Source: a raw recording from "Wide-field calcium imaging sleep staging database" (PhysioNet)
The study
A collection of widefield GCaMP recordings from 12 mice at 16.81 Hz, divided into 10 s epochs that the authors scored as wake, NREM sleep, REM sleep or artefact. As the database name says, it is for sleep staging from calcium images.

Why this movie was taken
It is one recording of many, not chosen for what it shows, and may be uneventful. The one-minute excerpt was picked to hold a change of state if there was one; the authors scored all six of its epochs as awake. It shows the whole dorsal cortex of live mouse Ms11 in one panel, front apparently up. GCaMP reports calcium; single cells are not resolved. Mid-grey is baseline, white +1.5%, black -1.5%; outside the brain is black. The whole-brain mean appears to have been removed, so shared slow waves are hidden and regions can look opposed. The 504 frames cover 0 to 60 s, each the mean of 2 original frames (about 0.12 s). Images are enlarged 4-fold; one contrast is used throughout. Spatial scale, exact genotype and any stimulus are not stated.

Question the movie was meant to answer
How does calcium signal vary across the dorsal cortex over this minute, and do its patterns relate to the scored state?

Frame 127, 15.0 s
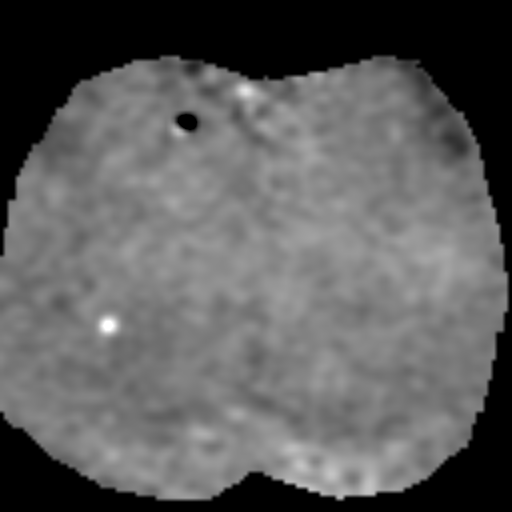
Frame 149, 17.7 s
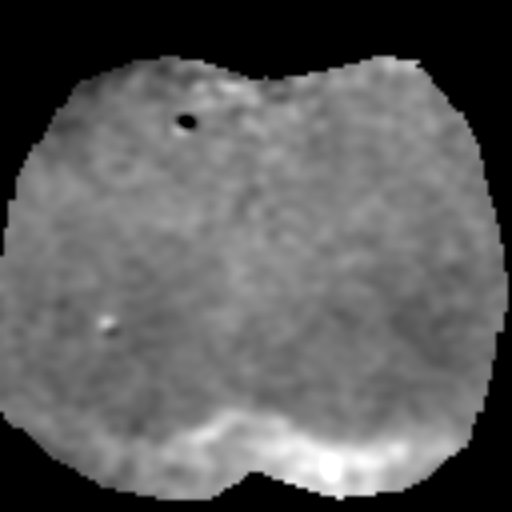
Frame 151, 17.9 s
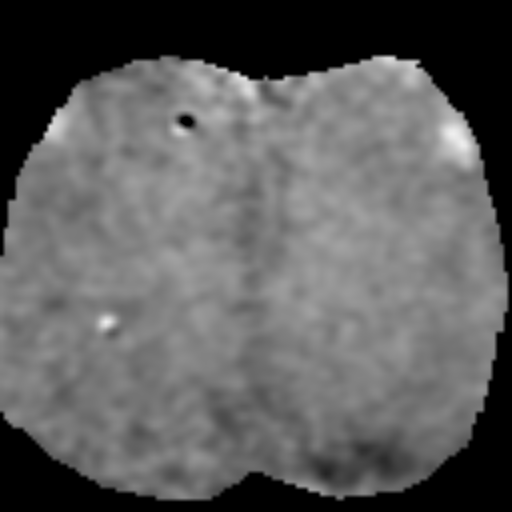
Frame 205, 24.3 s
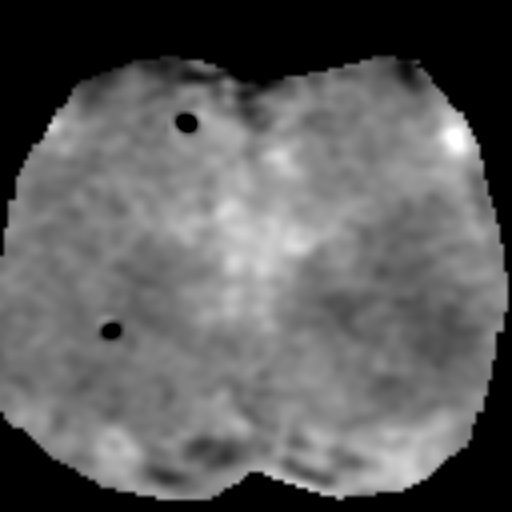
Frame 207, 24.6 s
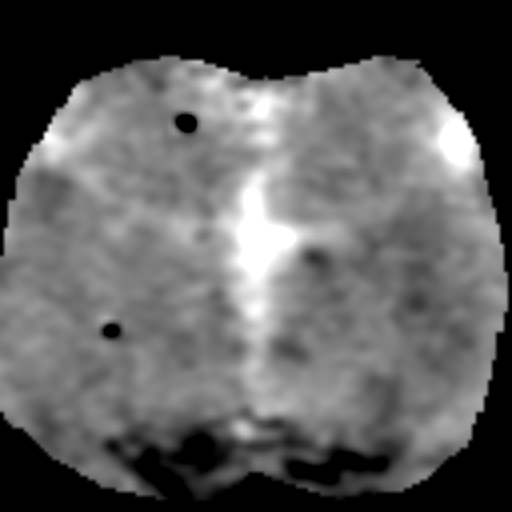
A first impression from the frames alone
The frontolateral 'edge' contains two sources that can be active separately. Seen: a compact round spot on the lateral margin is bright during or just after jolts (17.9, 24.6-25.6, 36.5, 37.6, 58.9 s), often while the front corner ahead of it is neutral or dark (24.3, 36.5 s). The front corner is instead bright as a broad strip at 8.5, 20.5, 30.8 and 54.6 s, when the compact spot is not prominent. The notes merge both into one edge. Inference: the compact spot may be movement-related tissue, muscle or edge signal, or a focal orofacial area. The front corner may be slower anterolateral motor activity or a different venous or edge source. Splitting them could explain why the edge seemed sometimes tied to jolts and sometimes not.

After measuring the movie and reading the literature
Two separate flickering patches at the imaging edge
At the front outer edge of this mouse's brain image, two neighbouring patches often brighten at different times, one briefly with image jolts and one more slowly; they may well lie outside the cortex, but what they are was not tested.

What the two patches are could not be tested: there is no atlas registration, raw reflectance, face video or GFP control. What can be tested is whether the bright frontolateral edge is one thing or two. In this movie it behaves as two.

Variability peaks at a compact lateral spot and at a front corner on each side. In the main movie 20 of 27 spot peaks had no peak of the neighbouring corner within 0.7 s, and 7 of 14 corner peaks had no spot peak. Spots rose at the moment of jolts (9 of 9 right, 8 of 9 left); corners did not do so reliably (4 and 6 of 9). Spot events lasted about 1 s and corner events 2-3 s on both sides. The right spot follows the distant left spot (r=0.57) rather than the nearby corner (r=0.09).

Several measurements pull the other way. The left spot and corner correlate at 0.54, and without jolts the left spot follows its corner more than the right spot. The bootstrap of the overall contrast includes zero. The margin is brightest at one site or the other in raw units, but after scaling by local variability the gap on the right disappears. A sliding source is therefore less likely, not excluded; no consistent lag was found.

Both sites recur at the same pixels in three other movies of this mouse, but separate timing is clear in only one, fc7. In fc10 most corner peaks coincide with spots (9 of 12), and corner events are not slower. A second mouse, Ms10, has a one-sided back zone that darkens in 10 of 11 jolts. Ms5 could not be used.

My reading, inferred, is that these are mainly non-neural edge signals. If the lab's usual 78 um pixel applies, the spot lies about 3.9 mm lateral, beyond tongue-jaw motor cortex at 2.6 mm, and a patch near there shows no jolt response in the main movie. But in fc7 the left patch dipped at all four jolts. The spots vary less in sleep epochs, yet one NREM-scored epoch contains a large bilateral spot event. Orofacial cortex therefore remains possible.

Frame averaging did not create the split: averaging by two or four more frames leaves correlations unchanged. Haemoglobin correction at the edge could have created the slow corner signal, and image shift the sharpest flashes; neither could be tested.

Movement and vascular components, and errors concentrated at edges, are already described for widefield calcium imaging (PMC10174627), and the lab warns of edge artefact. What is left is a practical caution for this mouse: split or exclude this margin before reading it as motor cortex.

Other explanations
1) Lateral orofacial sensorimotor cortex for the spot (about 15%). For: compact, partly bilateral, about 1 s events; median epoch SD wake 0.38-0.41 (17 epochs), NREM 0.13-0.21 (4), REM 0.14-0.19 (3). Against: position if 78 um/pixel, sign in Ms10, no clear rise at 2.6 mm. The sleep contrast is weak: the last NREM-scored epoch of fc11 holds one of the largest bilateral spot events (SD 0.50/0.39).
2) Slow anterolateral motor cortex for the corner (about 5%). For: about 2-3 s events in main. Against: far front-lateral; right patch near 1.5 mm shows nothing at jolts; not slower in fc10.
3) One source sliding along the edge (about 10%). For: right corner band moves within itself, overlap at 7 and 25 s, SD-scaled right gap not depleted. Against: no consistent lag, separate ICA maps, 20 of 27 spot peaks without a corner peak.
4) Image shift across static edges. Could make the sharpest jolt transients and could contribute to the opposite signs. Against as sole cause: same-sign bilateral spot rises, jolt-free events, bilateral spot r 0.32-0.66 in jolt-free frames. No static image exists to measure shift.
5) Processing. Mean removal adds nearly the same signal to both sites, so it is unlikely to separate them unless weights differ, but it can alter signs. Haemoglobin ratio correction could over- or under-correct at edges and create the slow corner signal; this was not testable. Further averaging by 2 or 4 frames leaves r unchanged (right spot-corner 0.08-0.09). Smoothing and enlargement blur the sites together rather than split them. The one-minute excerpt limits event counts.

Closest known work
Nearest: PMC10174627 (opened, passages read): spatial ICA of widefield GCaMP separates neural from vascular, movement and preparation artefact components; body or facial movements can create large artefacts; misclassified components mostly lie at the edge of the region or in the olfactory bulb. Same kind of source and method. Left as new: only the split of this frontolateral edge in one mouse.
PMC9976616 (opened, passages read): the same lab says optical imaging is often burdened by spurious artefact at field edges. Does not, in those passages, split the frontolateral edge.
PMC5648115 (opened, passages read): rig scale and processing; no such pair in the passages read.
PMC8285666 (opened, passages read): orofacial cortex and tjM1 coordinates; the neural alternative, more medial.
Not opened, abstracts only: PMC12119086, PMC7179949.

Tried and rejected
Repeated frames: none. Empty gap as proof against sliding: weakened, fails on the right after SD scaling. Homotopic-minus-within-side r: interval includes zero in main, fc11 and fc10; only fc7 excludes it (0.03-0.25). Slower corner as a general rule: rejected, main both sides and fc7 right side only. Spot-jolt locking as a general rule: rejected. Silent 2.6 mm patch: holds in main, not in fc7 left. Ms5 as absence control: unusable. Ms10 as replicate: opposite sign, one side, 6-8% clipping. A published eye or temporal-muscle signal in mouse widefield movies was searched for and not found.

